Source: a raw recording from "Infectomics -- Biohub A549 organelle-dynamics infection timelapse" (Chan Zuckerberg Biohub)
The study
Live A549 human lung adenocarcinoma cells carrying fluorescent organelle reporters are filmed over time on Mantis, a combined label-free and light-sheet microscope, uninfected or after Zika or dengue virus infection. The collection was made to follow organelle dynamics during infection.

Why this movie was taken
It is one of 12 dengue fields (MOI 5) with the ER marker; 12 uninfected fields are the control. Top panel: green = SEC61B (endoplasmic reticulum). A magenta viral sensor is listed, but this well shows only background there, so its cells appear to lack it and no channel tells which cells are infected. Bottom panel: label-free phase of the same field, one plane. 50 frames, 26.6 min apart, from 3.5 h to 25.24 h after infection (taking the archive's 'hours post perturbation' as the first frame); virus was added before filming. Scale 0.182 µm per pixel. Fluorescence is a projection that may not span the full cell depth, shown at fixed contrast with gamma 0.7; bright parts can saturate. Bleaching, drift and focus are uncorrected. Fields of one well may overlap. The field was not chosen for its content and may be uneventful.

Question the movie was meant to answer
Do ER distribution and brightness, and cell shape and behaviour, change over time after exposure to dengue virus, and if so how and in which cells?

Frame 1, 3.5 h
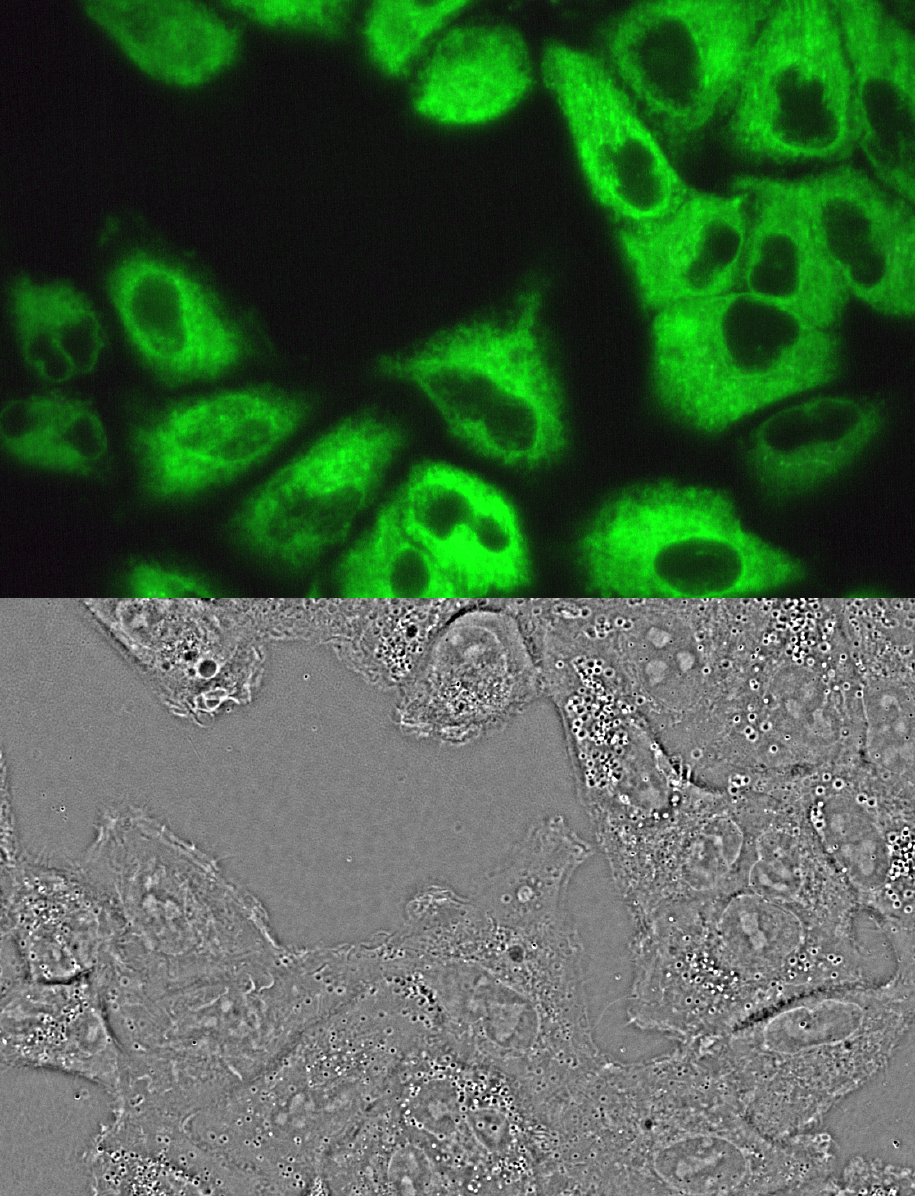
These A549 cells, a lung adenocarcinoma line with alveolar type II-like traits, carry tagged SEC61B, a subunit of the ER translocon that threads new proteins into the ER. The marker therefore outlines the continuous ER: dense membrane around the nucleus, a finer peripheral network, and the nuclear envelope, seen here as thin rims around unlabelled nuclei.

In other work, dengue enters by endocytosis, translates its RNA genome into a polyprotein at the ER, folds ER membrane into replication vesicles and buds new virions into the lumen. The movie tests whether such remodelling, or stress and death, becomes visible. At 3.5 h most infecting cells would probably be at entry or first translation, and nothing here identifies which cells are infected.

The cells look healthy and adherent. They form a packed island beside open substrate, and ruffled edges face the gap. The ER is thickest beside nuclei and thins outward, while phase shows lamellae reaching well beyond the bright ER. SEC61B brightness already differs greatly between neighbours, probably from reporter expression and cell thickness, so each cell is its own best baseline. Several nuclei are indented, and one bright cell has two nuclei or lobes. Refractile granules, possibly lipid droplets or lamellar bodies, crowd some cells, so granularity alone cannot signify infection.

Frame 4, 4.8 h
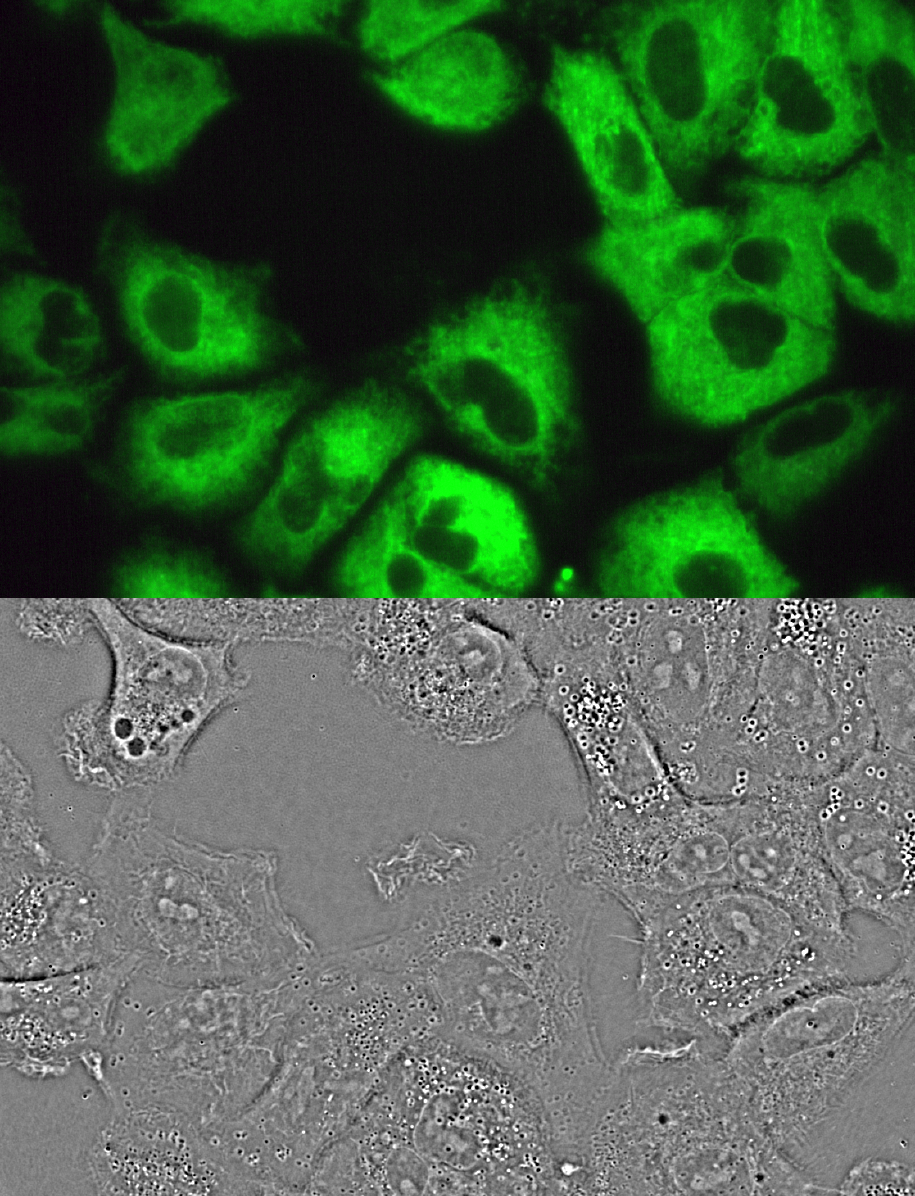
The cells at the edges of the gap are crawling and spreading, and their ER is being carried along with them. The cell at the upper left advances steadily into the open space behind a ruffling lamella, becoming triangular while its SEC61B-marked ER moves forward with the cell body. In migrating cells generally, actin polymerisation drives the lamella, and ER tubules follow along microtubules. Round vesicles cluster behind this ruffle and change in number and size; they are probably fluid-filled macropinosomes, though lipid droplets remain possible.

The central cell's pointed ER extension reaches farther out at 3.9 h, then draws back as the cell spreads a broader lamella. A folded ruffle appears at its free edge by 4.8 h. Peripheral ER detail also varies with focus, so its appearance at 3.9 h need not mean new tubules.

No lasting, field-wide change in ER brightness or layout is evident, and no cell visibly dies. This motility is ordinary for A549 cells and cannot be attributed to dengue.

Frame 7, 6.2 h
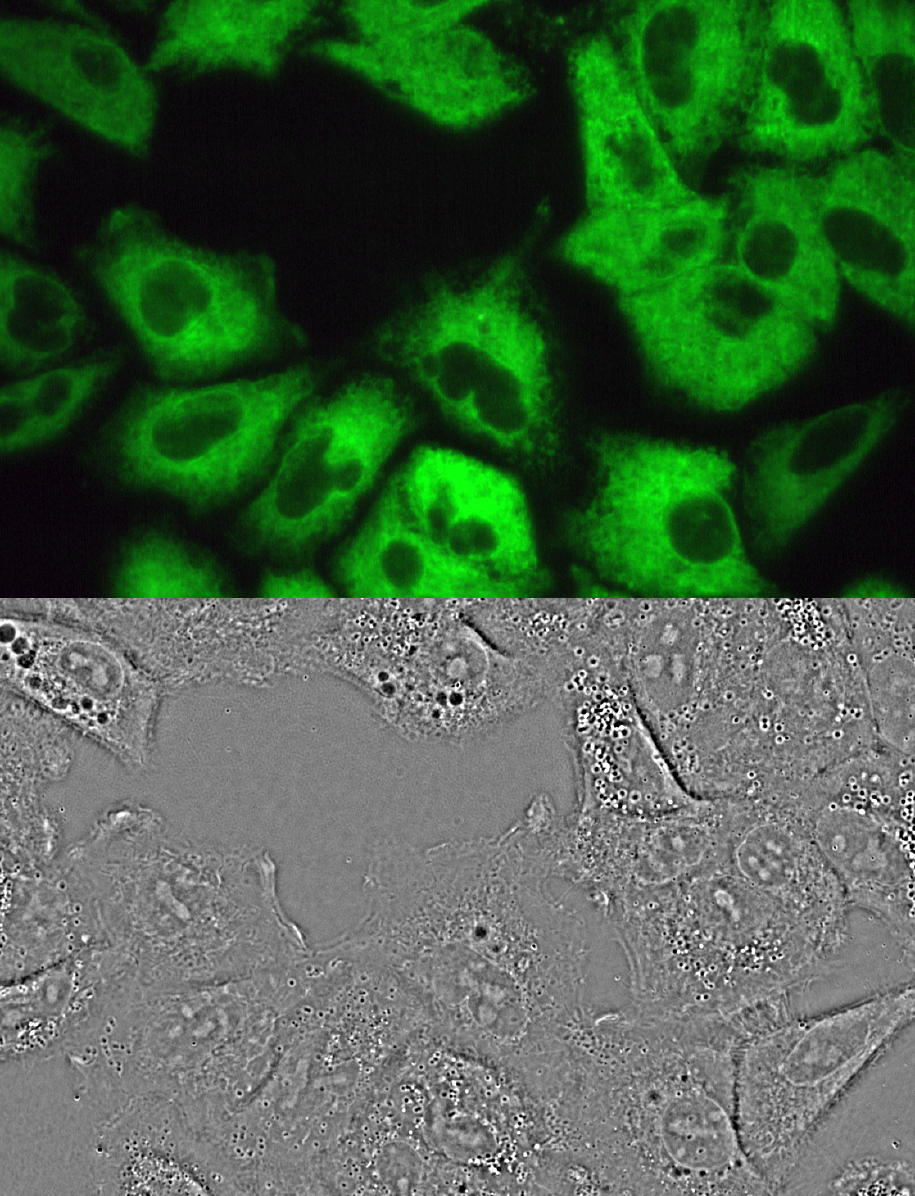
The cells keep crawling, and ruffling now appears coupled to fluid uptake. The upper-middle cell throws up a folded ruffle at its free edge at 5.3 h, and large vesicles appear inside it by 5.7 h, with more at 6.2 h. These vesicles are dark in phase while protein-dense nucleoli are bright, so they are probably watery macropinosomes; this weakens the lipid-droplet alternative. A549 cells carry oncogenic KRAS, which promotes macropinocytosis elsewhere, so infection is not needed to explain it.

The vesicle-rich upper-left cell did not keep its earlier heading: it turned, elongated and withdrew toward the field edge, taking its ER and vesicles along. The central cell extends a narrow, ER-containing process toward the right-hand cluster by 6.2 h, ending at a small ruffle, probably with ER drawn along microtubules. The lower-right cell's body, nucleus and ER advance toward the gap.

SEC61B shows no consistent brightening or perinuclear clustering across cells, and none visibly dies, so no dengue effect is distinguishable yet.

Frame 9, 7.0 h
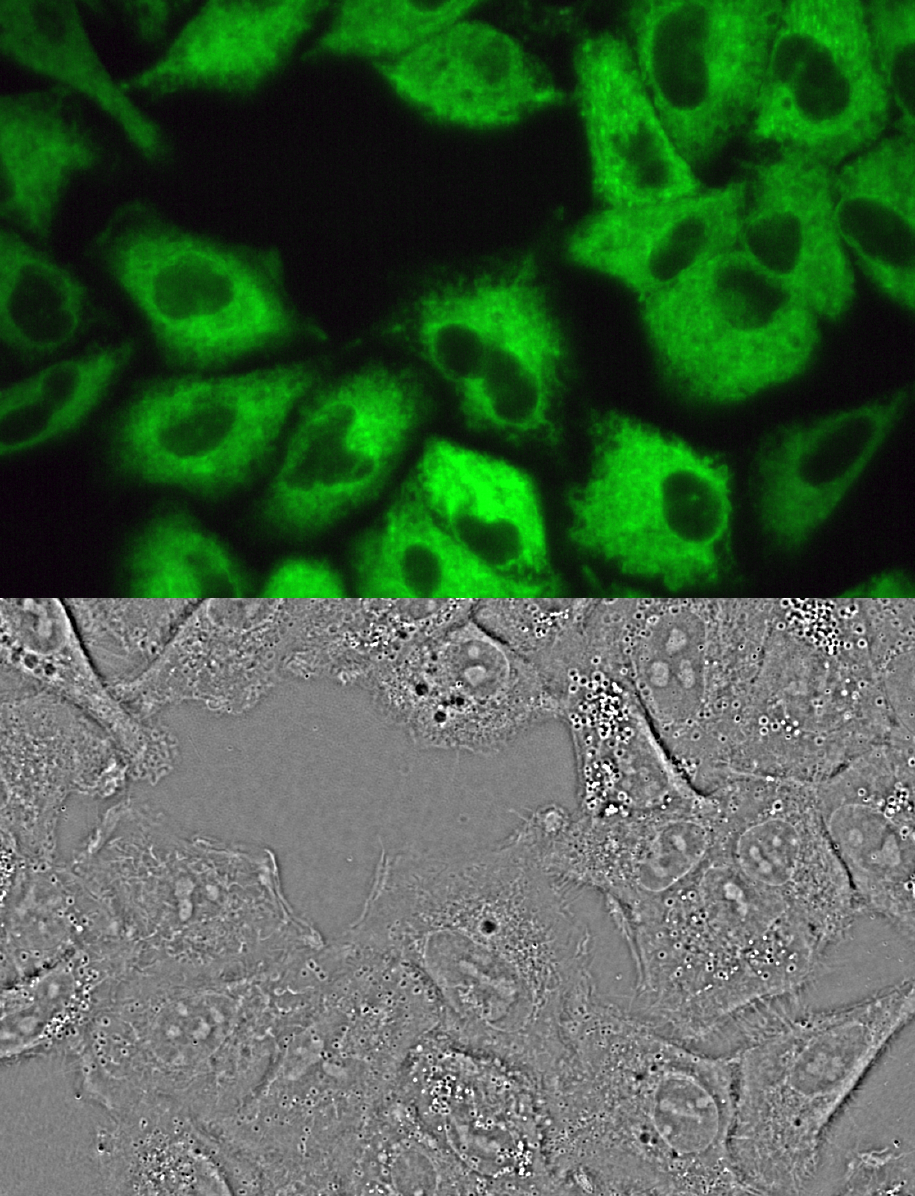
The cells are protruding, testing attachments and pulling back, and their ER follows each move. The upper-left cell stretches as its nucleus and main body travel roughly 10 µm toward the field edge, while its gap-facing end stays nearly anchored, becoming a long, ER-filled arm with a small ruffling tip. It is probably a still-adherent tail, although the ruffle means a competing front is possible. Below it, a neighbour spreads a lamella into the gap and its ER advances.

The central cell's ER process has largely withdrawn by 6.6 h, leaving only a faint remnant, so that extension was transient. The lower-right cell likewise sends out a thin, ER-containing spike at 6.6 h and loses it by 7.0 h, leaving a frayed peripheral ER, which focus may accentuate. The upper-middle cell stretches, then becomes compact, keeping its large vesicles.

Nuclear lobes shift their outlines in the central and brightest cells, probably through rotation or focus. SEC61B shows no shared brightening or clustering, and no cell dies, so dengue remodelling is still not distinguishable.

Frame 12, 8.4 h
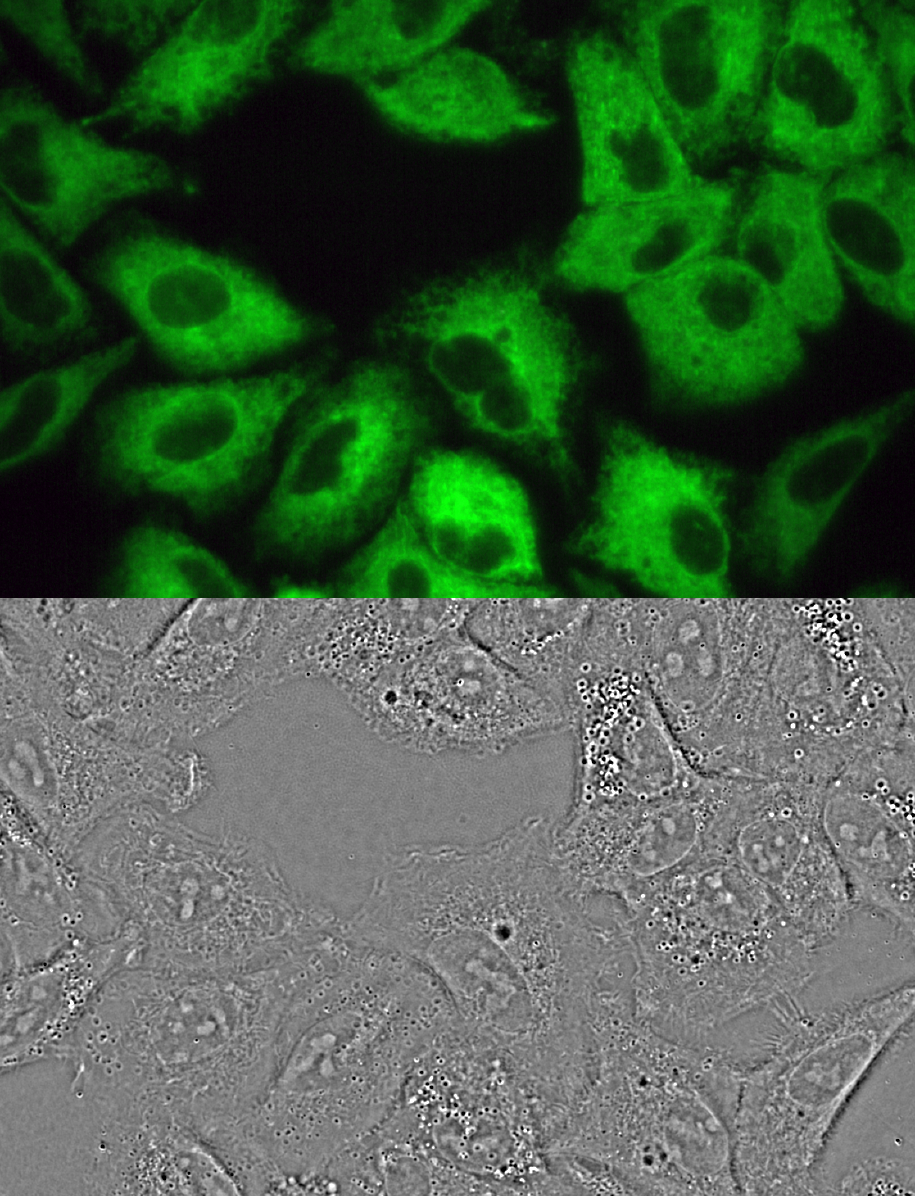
The upper-left cell has released its long, ER-filled arm, and a neighbour takes up the freed space. The arm is gone by 7.5 h, after its body moved the other way, which supports the still-adherent tail reading; probably its last adhesions gave way and actomyosin pulled it in. The neighbour below then advances into the gap behind a ruffle, bringing its nucleus into view by 8.4 h, with its ER drawn out toward the ruffle.

The central cell spreads a broad lamella along the gap edge, almost to the right-hand cluster, and its peripheral ER now shows as a loose fringe of tubules, though focus may contribute. Its one large phase-dark vesicle, about 2 µm wide and present since 3.5 h, coincides with a round hole in SEC61B. The hole has no rim brighter than the surrounding ER, so it is probably a separate vacuole displacing ER; a swollen cisterna, whose lumen would also look empty, should be outlined by the marker. The upper-middle cell's vesicles dwindle to one obvious large one, consistent with macropinosomes shrinking or fusing.

SEC61B dims slightly in many cells, probably mostly from bleaching, since uninfected fields dim too. No cell visibly dies, and no dengue effect is distinguishable.

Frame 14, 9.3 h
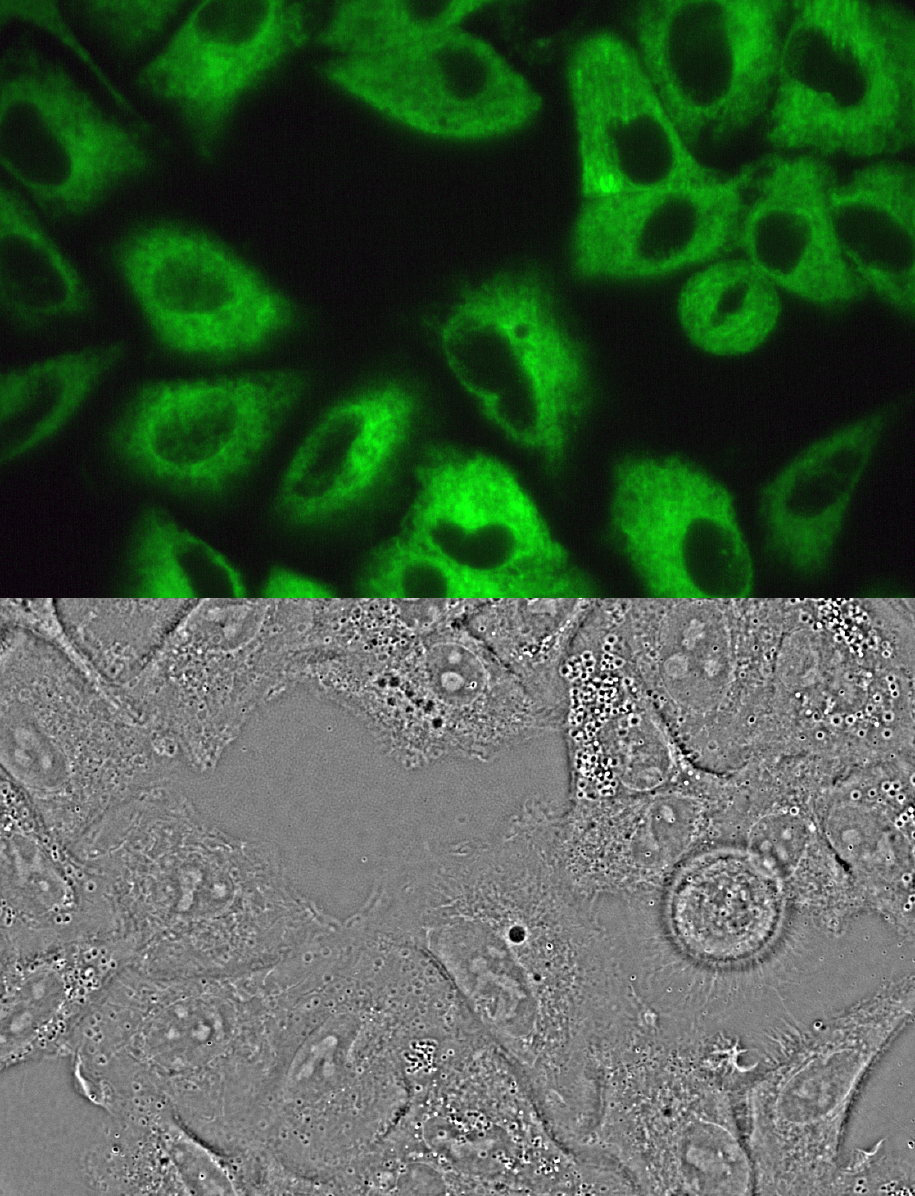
A cell on the free edge of the right-hand cluster is rounding up, most likely to divide. It is still spread at 8.8 h, although its nuclear region has shrunk and lost its clear rim, which suggests prophase or nuclear envelope breakdown. By 9.3 h it is a smooth sphere tethered by radiating retraction fibres. SEC61B curves around a narrow, ER-poor slit, probably the metaphase chromosomes and spindle; in other mitotic cells, ER is largely excluded from that zone. Early death could also round a cell, but its smooth outline, without blebs, and orderly ER favour mitosis. The next frames should decide. Division would show that this cell is cycling, not whether it is infected.

The upper-middle cell refills with phase-dark vesicles, consistent with renewed macropinocytosis, while the central cell keeps its large one. Many cells lose their fringe of peripheral ER together, so a focus shift is likelier than shared ER retraction. No dengue effect is distinguishable.

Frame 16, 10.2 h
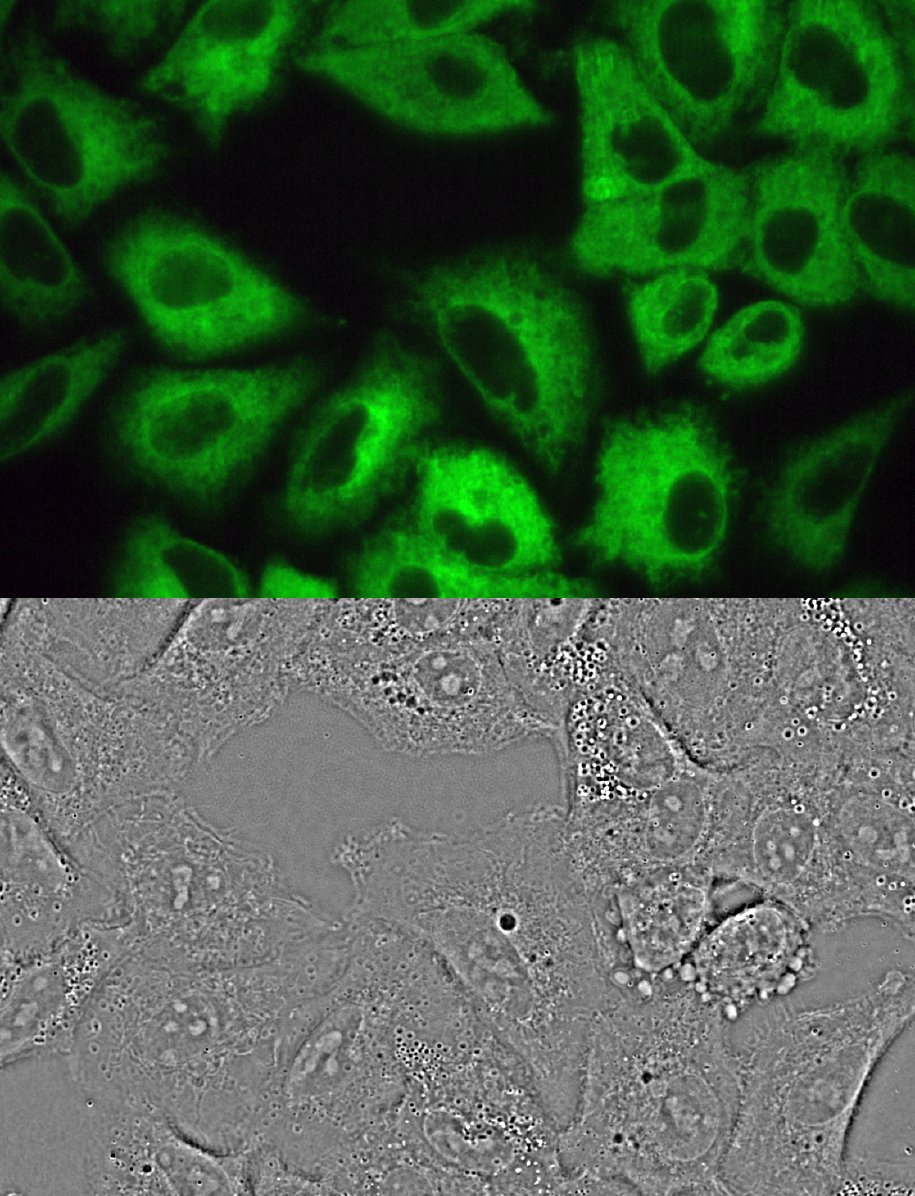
The rounded cell has divided, confirming mitosis rather than death. By 9.7 h it is two compact daughters of similar size, filled with SEC61B but without distinct nuclei. By 10.2 h each has an ER-poor nucleus with a SEC61B-marked rim, so ER membrane has probably re-formed the envelope around decondensing chromatin, all within two frames. An ER strand appears to cross or indent one new nucleus, probably reflecting a lobed shape or a fold. The daughters bleb at their outer margins, which is common as cells leave mitosis and rebuild their cortex; their reassembled nuclei and the angular, re-spreading outline of one argue against apoptosis.

The bright lower-right cell extends ER-filled projections by 9.7 h, then broadens with a frayed edge, while the central cell pushes a ruffling lamella into the gap. Peripheral ER fringes reappear in several cells, supporting the earlier focus explanation. This cell completed division after virus exposure, but its infection status remains unknown and no dengue-specific ER change is distinguishable.

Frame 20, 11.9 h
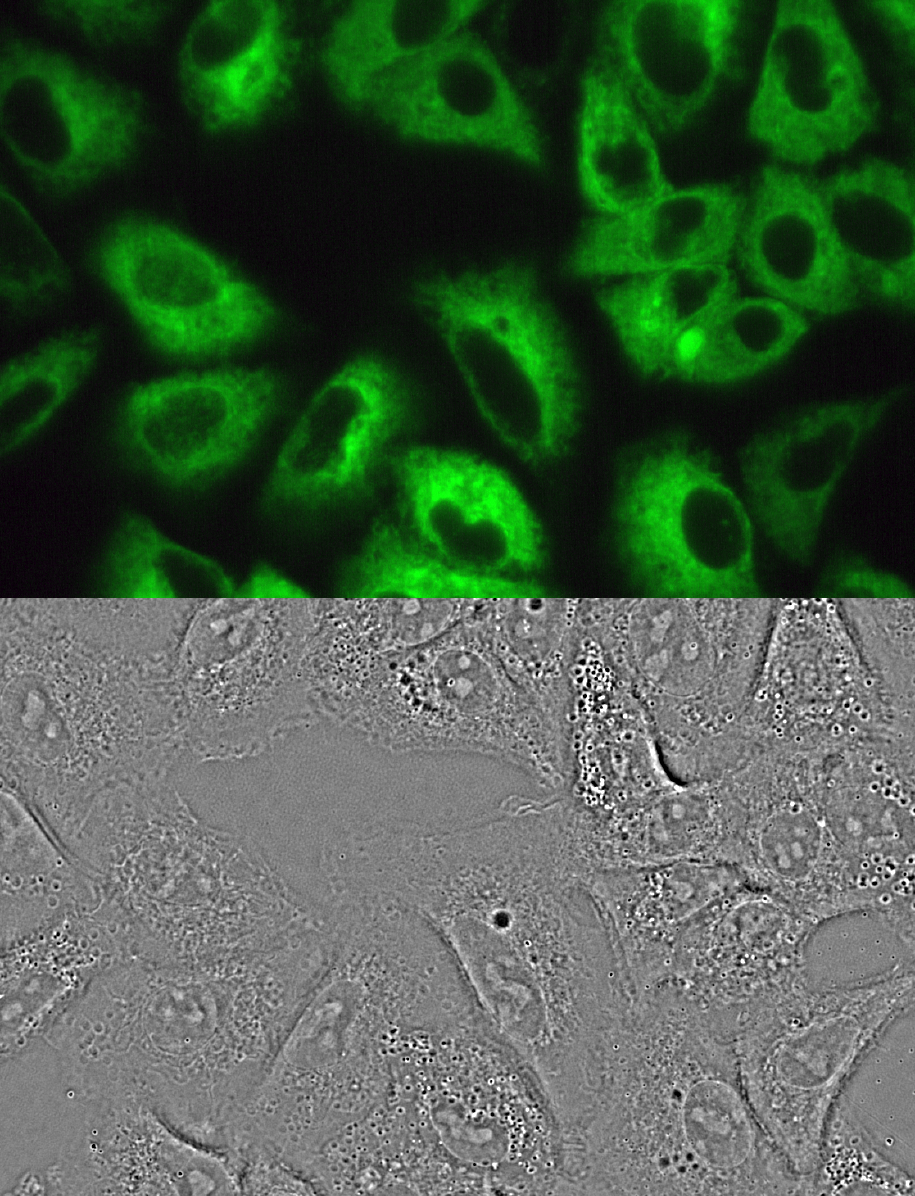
The new daughters are re-spreading, and one gathers a dense patch of SEC61B-marked ER. Both flatten back against the cluster. Blebs persist on the lower-right daughter through 11.5 h but are largely gone by 11.9 h, as expected when the cortex stabilises after mitosis.

At 10.6 h this daughter acquires a compact SEC61B-bright body at the end facing its sister, away from its nucleus. The body grows from roughly 3 to 5 µm by 11.5 h, then persists, so it is not a focus flicker. It is probably stacked or whorled ER, which overexpressed ER membrane proteins can produce elsewhere (PMC2737311); ER trapped near the division site is another possibility. Dengue-induced membrane rearrangement cannot be excluded, but the sister shows only a diffuse bright patch.

The upper-left gap-edge cell also concentrates ER beside its nucleus. From 11.0 h its juxtanuclear SEC61B brightens, by about a quarter between 10.6 and 11.9 h although the field as a whole is dimming, while it extends an ER-containing strand at 11.5 h and withdraws it. Retraction may thicken the cell there, but viral ER clustering is also possible. Peripheral ER fringes soften in many cells at 11.9 h, probably through focus. No field-wide dengue response is distinguishable.

